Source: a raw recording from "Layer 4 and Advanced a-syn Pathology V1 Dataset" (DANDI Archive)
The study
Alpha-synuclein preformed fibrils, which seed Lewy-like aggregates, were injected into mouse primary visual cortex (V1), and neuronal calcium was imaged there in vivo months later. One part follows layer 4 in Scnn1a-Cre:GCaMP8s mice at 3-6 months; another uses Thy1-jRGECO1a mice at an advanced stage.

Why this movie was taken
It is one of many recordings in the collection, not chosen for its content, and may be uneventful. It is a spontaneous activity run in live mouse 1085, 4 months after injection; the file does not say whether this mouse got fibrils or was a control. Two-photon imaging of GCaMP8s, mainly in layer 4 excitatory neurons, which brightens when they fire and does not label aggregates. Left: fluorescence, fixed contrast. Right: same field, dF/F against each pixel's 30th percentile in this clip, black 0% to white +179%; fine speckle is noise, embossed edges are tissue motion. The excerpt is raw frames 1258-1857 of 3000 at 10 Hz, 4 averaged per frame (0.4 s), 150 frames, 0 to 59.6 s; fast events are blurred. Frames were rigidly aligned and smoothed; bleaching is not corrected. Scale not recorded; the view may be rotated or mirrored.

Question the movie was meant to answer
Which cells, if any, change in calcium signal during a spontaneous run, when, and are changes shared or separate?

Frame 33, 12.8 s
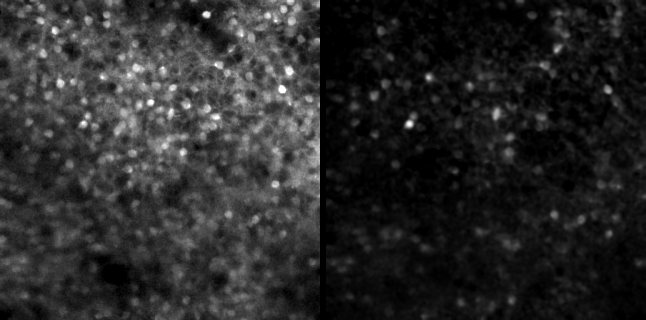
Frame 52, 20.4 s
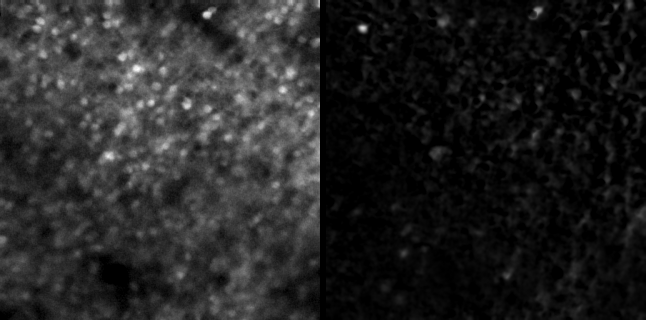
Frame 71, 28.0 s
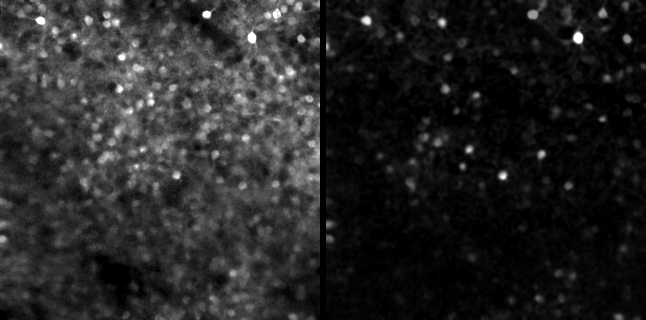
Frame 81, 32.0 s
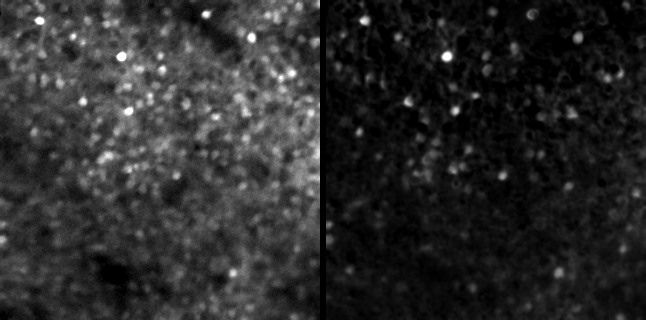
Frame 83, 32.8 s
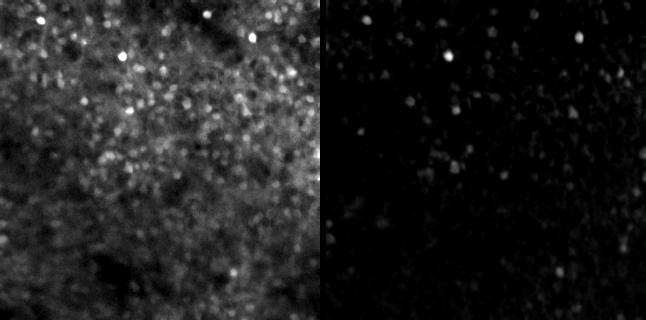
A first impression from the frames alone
Two largely different sets of neurons alternate and return after tens of seconds. Seen: the elongated soma, the irregular soma beside it and the cells just below are raised at 12-17 s and again in the same places at 44-53 s. A different border set, with the soma across the vessel, is raised at 25-30 and 35-40 s and partly at 59.6 s. The notes count 20 of 31 cells returning where about 3 are expected by chance, and only 2 of 31 shared with 25-30 s. Established: spontaneous ensembles recur in superficial visual cortex. Inference: layer 4 may switch between preferred states at brain movements. The main alternative is that the brain settles at one of two depths, because the inactive dark tissue features alternate slightly in the same pattern.

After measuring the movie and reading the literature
Two groups of visual-cortex neurons take turns
In one minute of imaging in one mouse's visual cortex, a group of about 28 nerve cells was bright for some seconds, gave way to a mostly different group of about 26, and then came back once; many of the rises happened while the tissue was still, so they look like real activity, but a small focus shift may help separate the groups and the cause is unknown.

Some tests come first because they are missing or mixed. No z-stack, inert label or eye and running record exists for this clip, so depth-matched recurrence could not be tested cleanly, and the cause of switching is untested.

What is seen: one set of cells (A) is bright at about 12-18 s, a mostly different set (B) at about 25-40 s, and A again at about 44-54 s. Of 39 and 41 bright cells in the two A periods, 25 are shared against 8.3 expected; A and B periods share 2-3 against 6-7. A search over all block pairs, not using my chosen periods, gives a return that none of 1000 time-shifted versions matched. The result holds in the 141 cells without clipped pixels. But the sets are not exclusive: in the opening seconds 17 of 28 A cells and 13 of 26 B cells are partly on together. B only dips between its two periods. The recurrence is therefore one return of one set.

Is it focus? Partly, perhaps. In motionless frames 24-44, 22 of 28 A cells make at least half of their A-B change, while 1 of 26 B cells rises. For B the count is weaker, 14 of 26 in each of two still stretches. Cells rise at different times, and A cells vary separately within their second period. I read these rises as mainly real calcium activity (about 85%).

Who belongs to which set is less secure (about 60% independent of depth). Dark landmarks more than 20 px from switching cells also tell A from B, and already read A-side before A turns on. That is what a small depth offset would give. Against depth as the sorter, 13 of 26 B cells reach half their level in the opening seconds, when landmarks also read A-side. Removing landmark signals weakens or reverses the recurrence, but they follow activity too. Comparisons of low-activity images were mixed: 0.971 across sides, but 0.957 between two A-side moments, one of them in a motion bout.

Handovers lie near movement bouts, yet one bout leaves B in place. Head-fixed mice pair saccades with attempted head turns, so two gaze positions are a plain alternative to preferred internal states, although known V1 saccade responses are brief. This is inference.

The return exceeded its null in 0 of 4 other spontaneous movies, one of the same mouse. The nearest paper I opened reports recurring spontaneous ensembles in layer 2/3; what is left as new is a single example in a layer-4-targeted line. The mouse's treatment is unknown, so nothing here bears on alpha-synuclein.

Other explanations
1. Two resting depths. As sole cause about 10%; as a contributor to who appears in which set about 50%. For: landmark results above; held-out landmark axis separates A from B by 7.6-7.8 SD and its course follows the somata; landmark rms A-B 0.025-0.032 against 0.019 within a state. Removing 2 landmark components cuts A1-A2 from 0.35 to 0.10, and 3 reverse it to -0.97. These components correlate with soma activity by up to 0.67, so neither side wins that test. Low-activity images are also mixed: 24-27 against 84-86 match at 0.971 (two B-side moments 0.974), but A-side 24-27 against 141-143, a motion-bout moment, match at only 0.957. Against: still-frame rises.
2. Gaze shifts between two positions (visual input or eye-position signal): about 35%, inference. For: saccades accompany attempted head rotation (PMC8747496). Against: published saccade responses are brief, and V1 layer 4 has low saccade-responsive rates (PMC10506534).
3. Arousal or movement state: about 25%, inference. Field brightness drops about 30% around handovers. Against: both sets follow movement and both are on in still periods.
4. Intrinsic preferred network states: about 15-20%, inference. Against: one return, mixed start, none in 4 other movies.
5. Chance at the level of periods: about 10-15%. Shifted-trace nulls break shared timing, so they reject independent cells, not a chance repeat among about five periods.
6. Bleaching or splicing: opposite, reversible changes argue against both.

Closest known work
Nearest: PMC8376248 (opened, passages), recurring spontaneous ensembles in awake mouse visual cortex. Same: two-photon, spontaneous recurrence of cell sets. Differs: layer 2/3, weeks. Left as new: only the layer-4-targeted line and the roughly 10 s handovers near brain movement, with one return in one movie.
PMC8389421 (opened, passages): rat visual cortex stays in one spontaneous state then jumps to another. Differs: surface electrodes, no cell identity.
PMC9534749 (opened, passages): V1 saccade responses, also on grey and with retinas silenced. Differs: time-locked and short.
PMC10506534 (opened, passages): saccade responses by Cre line, including Scnn1a. Differs: no plateau sets.
PMC8747496 (opened, passages): eye and attempted head movements in head-fixed mice; no V1 imaging.
PMC7318612 (opened, passages): z-motion makes some synaptic profiles rise and others fall; says somata change relatively little over a few microns.
PMC8643497 (opened, passages): fibril-seeded mice, somatosensory layer 2/3; no alternating sets.

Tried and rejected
Depth regression on landmarks: contaminated by activity, result unstable. Landmark change against local neuropil change: weak (rho -0.22), so contamination is not proved. Edge-fill lines as a record of lateral shift: no clear A/B pattern. Registering the two same-mouse fields: failed.
Processing checks. I measured the left fluorescence panel, linearised, not the percentile-based dF/F panel. Bright-end clipping touches 11 of 28 A and 12 of 26 B cells; in the 141 unclipped cells the result holds with fewer cells: A1/A2 share 12 (3.8 expected), B1/B2 9 (1.8), A1/B1 1 (2.6). Four-frame averaging and smoothing blur fast events and add serial correlation, but cannot create a return after 30 s. Rigid alignment removes lateral shift only, so a depth change would survive it. The one-minute excerpt limits the count of returns and could make a chance repeat look special.

